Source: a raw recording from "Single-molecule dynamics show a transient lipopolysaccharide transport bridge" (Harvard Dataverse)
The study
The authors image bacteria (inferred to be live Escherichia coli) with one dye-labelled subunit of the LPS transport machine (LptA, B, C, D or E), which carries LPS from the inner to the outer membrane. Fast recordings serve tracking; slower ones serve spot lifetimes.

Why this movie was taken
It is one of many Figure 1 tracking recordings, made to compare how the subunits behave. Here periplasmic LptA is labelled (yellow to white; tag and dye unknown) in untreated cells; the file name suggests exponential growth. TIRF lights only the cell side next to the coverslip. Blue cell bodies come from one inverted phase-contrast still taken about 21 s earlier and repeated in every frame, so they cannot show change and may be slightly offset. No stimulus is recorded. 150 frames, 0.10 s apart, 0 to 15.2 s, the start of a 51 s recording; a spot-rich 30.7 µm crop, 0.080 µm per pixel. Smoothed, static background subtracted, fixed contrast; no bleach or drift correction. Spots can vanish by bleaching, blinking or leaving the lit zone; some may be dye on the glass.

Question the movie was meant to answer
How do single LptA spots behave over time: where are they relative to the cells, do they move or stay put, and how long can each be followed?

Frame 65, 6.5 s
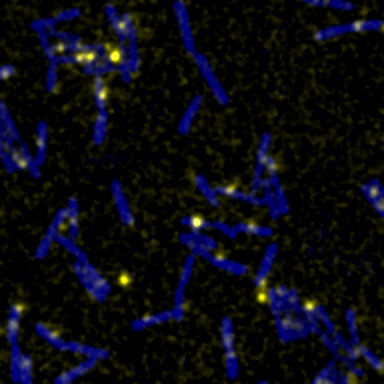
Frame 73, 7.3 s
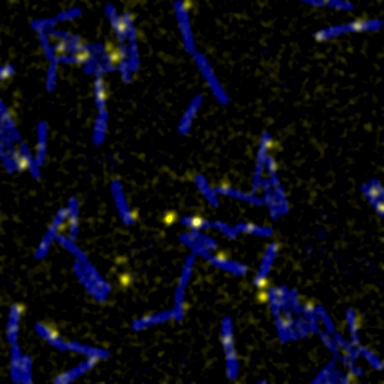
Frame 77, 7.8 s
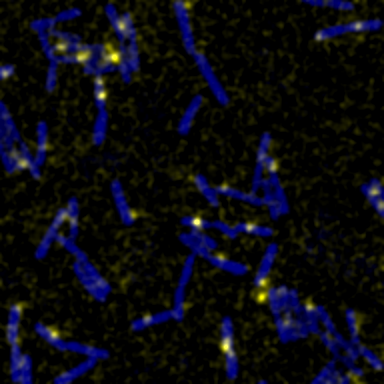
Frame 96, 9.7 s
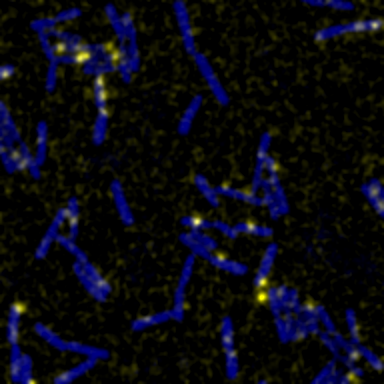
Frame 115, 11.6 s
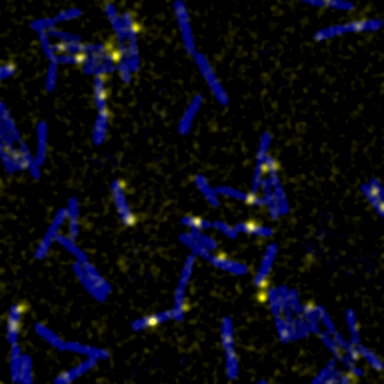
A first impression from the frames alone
A compact LptA spot pauses, travels about 0.9 µm along one rod, then stops: a possible slow mobile LptA state. The per-frame notes follow one peak that holds for about 0.3 s near the cluster, passes through intermediate positions, and stops by 8.7-8.9 s. The contact sheets agree on its position at 8.2 and 8.7 s. Free periplasmic LptA should blur within one frame, and LptA in a complete bridge should barely move. An intermediate speed suggests a third state, perhaps LptA on LptC/LptB2FG in the inner membrane before it joins LptD (inference). The background does not describe such a state. This is one clear track, and neighbouring dyes lighting in sequence are not fully excluded.

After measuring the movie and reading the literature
One LptA spot slides along a cell
In one bacterium, one labelled LptA spot slid about 0.95 µm within a second, a movement seen at that size in only 9 of 860 LptA track windows but in 110 of 296 for its inner-membrane partner LptC; whether LptA was riding on LptC was not tested.

What could not be tested comes first: nothing in the opened material shows what carried this LptA. That needs two-colour LptA-LptC or LptA-LptD tracking, LptD depletion, LptC unable to bind LptA, and fixed cells.

LptA is the soluble link of the bridge that carries LPS between the membranes. A complete bridge should hold it nearly still, and free LptA should blur in 100 ms (established knowledge and inference). The reader saw something between the two.

The motion is real, in one event in one cell. A spot of normal width appears at frame 79 at the cluster end of one rod, holds for four frames, crosses intermediate positions, and is about 0.95 µm away by frames 87-90. Static spots, including one in the same rod, do not shift meanwhile. One moving source is preferred by BIC over one to five fixed sources, although five fixed sources fit marginally better in raw residuals. Smoothing, enlargement and a fixed background subtraction cannot make a spot travel.

'Then stops' is too strong. After about 0.4 s the spot dims, and what follows is off-axis and intermittent, perhaps another molecule. Stop-and-go or directed travel is nominally unlikely by chance (p about 0.01-0.04), but the track was hand-picked; simple diffusion remains adequate.

Is it a third state? Steps this large occur in 9 of 860 LptA windows (three movies), 0 of 150 LptD, 110 of 296 LptC and 27 of 179 LptB. That points towards the inner-membrane complex. Several measurements temper this. Travel of at least 0.9 µm is uncommon even for LptC (23 of 296) and LptB (2 of 179). Two LptA movies exceed their time-shuffles (6/115 against 1-2; 8/142 against 0-3), but the main movie does not (2/87 against 0-2), and LptD gives 2/58 by the same criterion. The shared D of about 0.1 µm²/s is partly imposed by selection, since those two LptD tracks also give 0.092. Thus a rare mobile LptA population is plausible; that it is LptA on LptC is inference, at about even odds. An LptC-LptA complex is known in vitro, Kd about 4 µM.

The source paper could not be opened, and its Figure 1 may already contain such tracks. The nearest paper opened, on flagellar basal bodies, reports about 5% mobile before capture, with the assembly link tested by mutants. What is left as new is one measured LptA track with LptC-like steps: a real, modest observation.

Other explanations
(1) Neighbouring fixed dyes lighting in order: needs five sources to match the fit and loses on BIC; no fixed-cell control. Probability 0.04. (2) Free periplasmic LptA or a free oligomer: the spot is not broadened, and strong blur is expected for a free monomer (inference; injection did not measure width). Injected D=2 molecules still gave 4/30 mobile tracks, so the tracking criterion alone does not exclude it. Probability 0.06. (3) LptA on a mobile LptD/E or another outer-membrane partner: 0/150 LptD windows move as much, one movie only. Probability 0.1. (4) LptA on another inner-membrane carrier, or nonspecific, misfolded or tag-driven membrane association: untested. Probability 0.3. (5) Drift or cell motion during frames 79-90: against it, static references including the left spot in the same rod. Below 0.01. (6) Hand-over to another molecule or to the neighbouring cell: unlikely in frames 79-90, quite possible from frame 91.

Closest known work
Nearest opened: PMC12153297, B. subtilis flagellar basal bodies: about 5% mobile, the rest static, mobility marking early assembly before capture. Same: a rare mobile form of a mostly fixed envelope machine. Differs: organism, machine, far slower motion threshold, and there the link to assembly was tested by mutation and induction; here it was not. PMC5575297 (opened): LptC-LptA complex in vitro, Kd about 4 µM, partly dissociating; makes an LptC-LptA intermediate plausible, no cell tracking. PMC12498426 (opened): cites the source for LPS stabilising the bridge and lengthening its lifetime; passages read contain no LptA tracking. PMC13742822 (opened; only abstract-length text): cryo-EM of LptB2FGC with LptH, the LptA homologue; no dynamics in the text available. PMC10794137 (opened) and PMC12738788 (opened): words searched gave nothing on LptA mobility. PMC8727689: abstract only, LPS-dependent complex stability. PMC10842706 (source): tried, not opened. Left as new: one measured LptA track with LptC-like step size; it may already be within the source's Figure 1.

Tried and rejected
First reference fits used wrong y positions; redone in a check. Linking frames 79-105 as one molecule rejected: dimming, off-axis shift, gap. Permissive 5-sigma tracking gave D>0.05 in 13%, 8.5% and 10.6% of LptA tracks and 7% of LptD; replaced by 8-sigma, no-gap linking with time-shuffles, giving 2.3%, 5.2%, 5.6% and 3.4% on a stricter criterion. LptC also shows 5-7 mobile tracks when shuffled (203 real), so mislinking is not zero. Injection recovered 3, 16, 10 and 4 of 30 at D=0.05, 0.15, 0.5 and 2.0: about half of event-like movers are missed and some links are false, so the mobile fractions are neither upper nor lower bounds. Positive step correlation (0.38 in frames 79-90) is somewhat more than localisation error would give; motion blur could add it, 11 steps cannot decide. Processing: smoothing, 2x enlargement and one static background cannot create a moving spot; they correlate pixels and so weaken the BIC. The event peaks at 242, below saturation. The spot-rich crop, first 15 s and choice of track bias any frequency. TIRF projection may shorten sideways motion but not produce the travel along the rod (inference).

